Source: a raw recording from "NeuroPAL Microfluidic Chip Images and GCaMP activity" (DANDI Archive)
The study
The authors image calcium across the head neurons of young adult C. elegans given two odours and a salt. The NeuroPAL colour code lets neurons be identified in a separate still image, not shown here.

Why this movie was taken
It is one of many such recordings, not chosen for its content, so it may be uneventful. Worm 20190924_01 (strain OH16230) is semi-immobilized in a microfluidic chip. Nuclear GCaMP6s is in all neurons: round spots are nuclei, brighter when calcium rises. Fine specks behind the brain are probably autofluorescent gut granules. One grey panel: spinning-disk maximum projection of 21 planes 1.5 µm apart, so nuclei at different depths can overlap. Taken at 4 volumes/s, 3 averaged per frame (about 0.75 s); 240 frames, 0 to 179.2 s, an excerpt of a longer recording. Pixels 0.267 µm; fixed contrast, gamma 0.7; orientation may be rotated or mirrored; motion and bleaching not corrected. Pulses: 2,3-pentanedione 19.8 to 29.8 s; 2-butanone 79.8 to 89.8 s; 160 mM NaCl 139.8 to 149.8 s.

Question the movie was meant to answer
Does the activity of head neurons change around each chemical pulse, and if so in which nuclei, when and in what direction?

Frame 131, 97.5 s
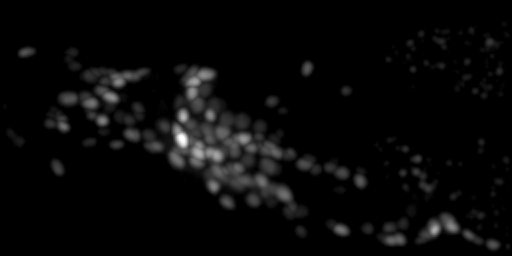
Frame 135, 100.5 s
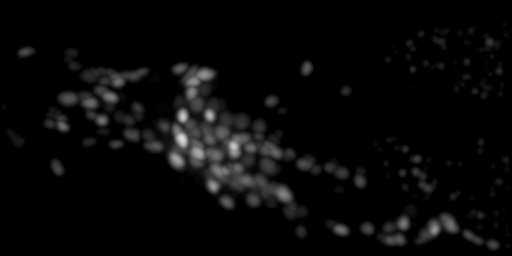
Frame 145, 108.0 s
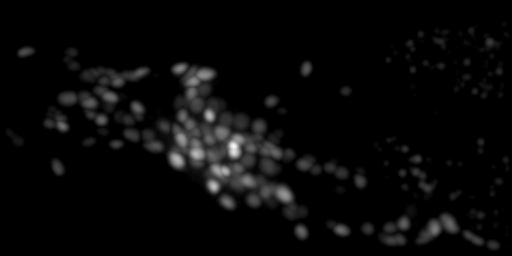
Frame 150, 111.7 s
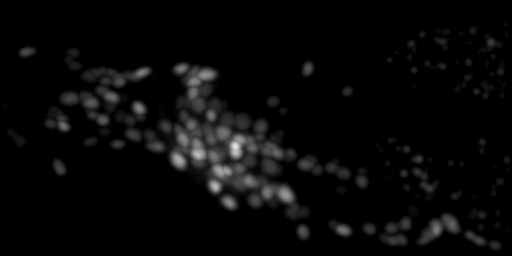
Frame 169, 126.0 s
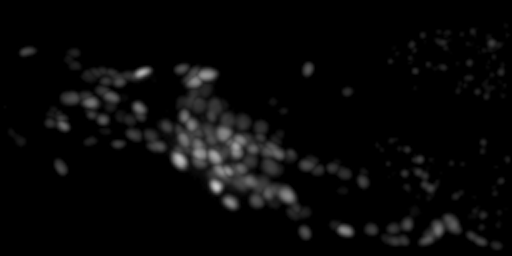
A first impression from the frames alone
An OFF neuron stays high for more than 30 s after butanone but recovers faster after salt. Seen: this neuron dims during butanone and roughly doubles from about 92 s. It still looks bright in the close-ups through the active episode to about 129 s, and is moderate by 132.7 to 138 s. After salt it rebounds by 152.2 s but is below its pre-salt level by about 169 s. Indicator decay alone would not give such different durations in one cell. Inference: the removal response may be held up by the network state, or butanone removal may leave a longer sensory after-effect. AWC-ON is a candidate only.

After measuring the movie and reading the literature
Odour-removal signal outlasts salt-removal signal in one neuron
In one worm a nerve cell that brightens when a smell or salt is taken away stayed bright roughly twice as long after the smell as after the salt; similar cells in two other worms given the same order did likewise, but the one worm given salt first showed the opposite, so the cause could be order rather than chemical.

What could not be tested comes first. The neuron's identity, repeated pulses and depth-resolved data were unavailable, and chemical and order are confounded: all 3 worms of 3 that show a longer butanone signal received pentanedione, butanone, then salt, while the 1 usable worm in another order shows the reverse.

Within the main movie (1 cell, 1 trial of each), a nucleus behind the brightest front cell is dim during butanone and salt and bright after each. After butanone it rises from 27 to 70 units, holds to about 112 s, and is still 48 at 131-136 s; after salt it rises from 25 to 59 and is 40 about 20 s later. At 27.5 s it retains 0.81 of the rebound against 0.40. Neighbouring ON cells fall within 3-4 s, so the sensor does not explain this, nor does slow bleaching.

The maximum projection did produce part of it. At 103-125 s the bright footprint shifts left and returns, as a network-active signal overlaps. The opposite edge, unrelated to that activity, has equal peaks yet still retains 0.64 against 0.37, with half-times of about 33 and 17 s. One further edge pixel, beside a dimming neighbour, shows no plateau, and once falling, the two decays look closer (55 to 45 units in 9.8 v 7.5 s). Averaging over 0.75 s cannot make differences of 15 s. The excerpt cuts the salt tail at 29.4 s, so durations were compared at matched times.

A hold-up by network state is not well supported: the rise comes before the episode, the decline begins inside it, and the clean edge has no bump in the earlier episode. But the ROI falls fastest at both episode ends, which I attribute to overlap, and in two other worms activity partly tracks the cell.

Other worms: two agree (0.86 v 0.22, clipped; 1.05 v 0.56). The salt-first worm is opposite in two cells (0.57 v 0.70; 0.01 v 0.56), with strong fading. A butanone-first worm has too small a salt rebound, and its sign depends on bleach correction; another has no match.

An AWC-like cell fits butanone inhibition and overshoot, and AWC transients lasting about 40 s are known; ASE is a rival. Recovery is known to vary with dose and history. What remains new is a small within-cell contrast with salt. The source papers could not be read. I judge it known OFF-neuron kinetics, exaggerated by overlap, with stimulus order as an untested lead.

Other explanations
1. Plateau entirely the overlapping nucleus: it contributes at 103-125 s, but 96-99 and 128-139 s have the OFF-cell footprint (r 0.90-0.92) and the clean edge keeps 0.64 v 0.37. For it: (204,153) shows no plateau. 0.15.
2. Network state holds the cell itself high. Against: the rise precedes the state and the decline starts at about 112 s inside it; no state bump on the clean edge; in 20191104_10 the main activity component falls at about 122 s and the cell stays up to about 139 s. For it: the ROI falls fastest at the end of both state episodes (-1.74/s at 61-65 s, -1.13/s at 128-132 s), which I assign to overlap; in 20190924_02 the pre-butanone ramp tracks the main component, and in 20191104_10 the butanone signal begins during a high state. 0.15.
3. Chemical-specific after-effect or slow butanone clearance: slower half-rise (3.0 v 1.4 s) fits; the salt-first worm is against a fixed rule. Part of the best explanation, not separable from order.
4. Bleaching, motion, saturation or sensor decay: not the main cause in the main movie. 0.04.
5. Butanone and salt answered by two nuclei: rebound difference centroids differ 1.6 px in y; against one dark baseline they lie within 1.2 px in the uncontaminated windows. In 3D still possible. 0.06.

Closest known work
Nearest: PMC4935464 (Cho 2016, passages opened): butanone suppresses AWC-ON; removal gives an overshoot or, above 11 µM, slow recovery; recovery time depends on dose and odour history. Same: a butanone-inhibited neuron with variable recovery. Differs: 30 s pulses, its slow recovery is return from suppression, no salt comparison in the passages read.
PMC3426523 (AWC model, passages opened): cites earlier data that AWC calcium peaks within 10 s of odour removal and returns to baseline in about 40 s, which covers the butanone duration here.
PMC4577979 (passages opened): AWC and ASE both respond to benzaldehyde removal, ASE more slowly and longer, so ASE is an identity rival.
PMC13661047 (passages opened): whole-brain OFF sensory clusters for bacterial stimuli. PMC6894930, PMC9232122 (passages opened): odour inhibition of AWC and its context dependence.
Left as new: only a within-cell difference in duration between butanone and salt removal, one trial each, confounded with order.

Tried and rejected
First registration stalled at zero shift for many frames; replaced. Leakage from the adjacent ON cell: it dims at removal, opposite to the signal. (204,153) as a clean edge: flank of a dimming neighbour, though it counts as a measurement against. 20190929_06 (226,151): not suppressed by butanone, not a match. Bleach correction in 20190928_11 (tau 142 s) is too strong to trust; both versions are quoted. Pentanedione gives no rebound in the main cell; in 20191104_10 a rebound of about 4 units did not decay, too small to use. Searches found no primary report of AWC responses to salt removal.

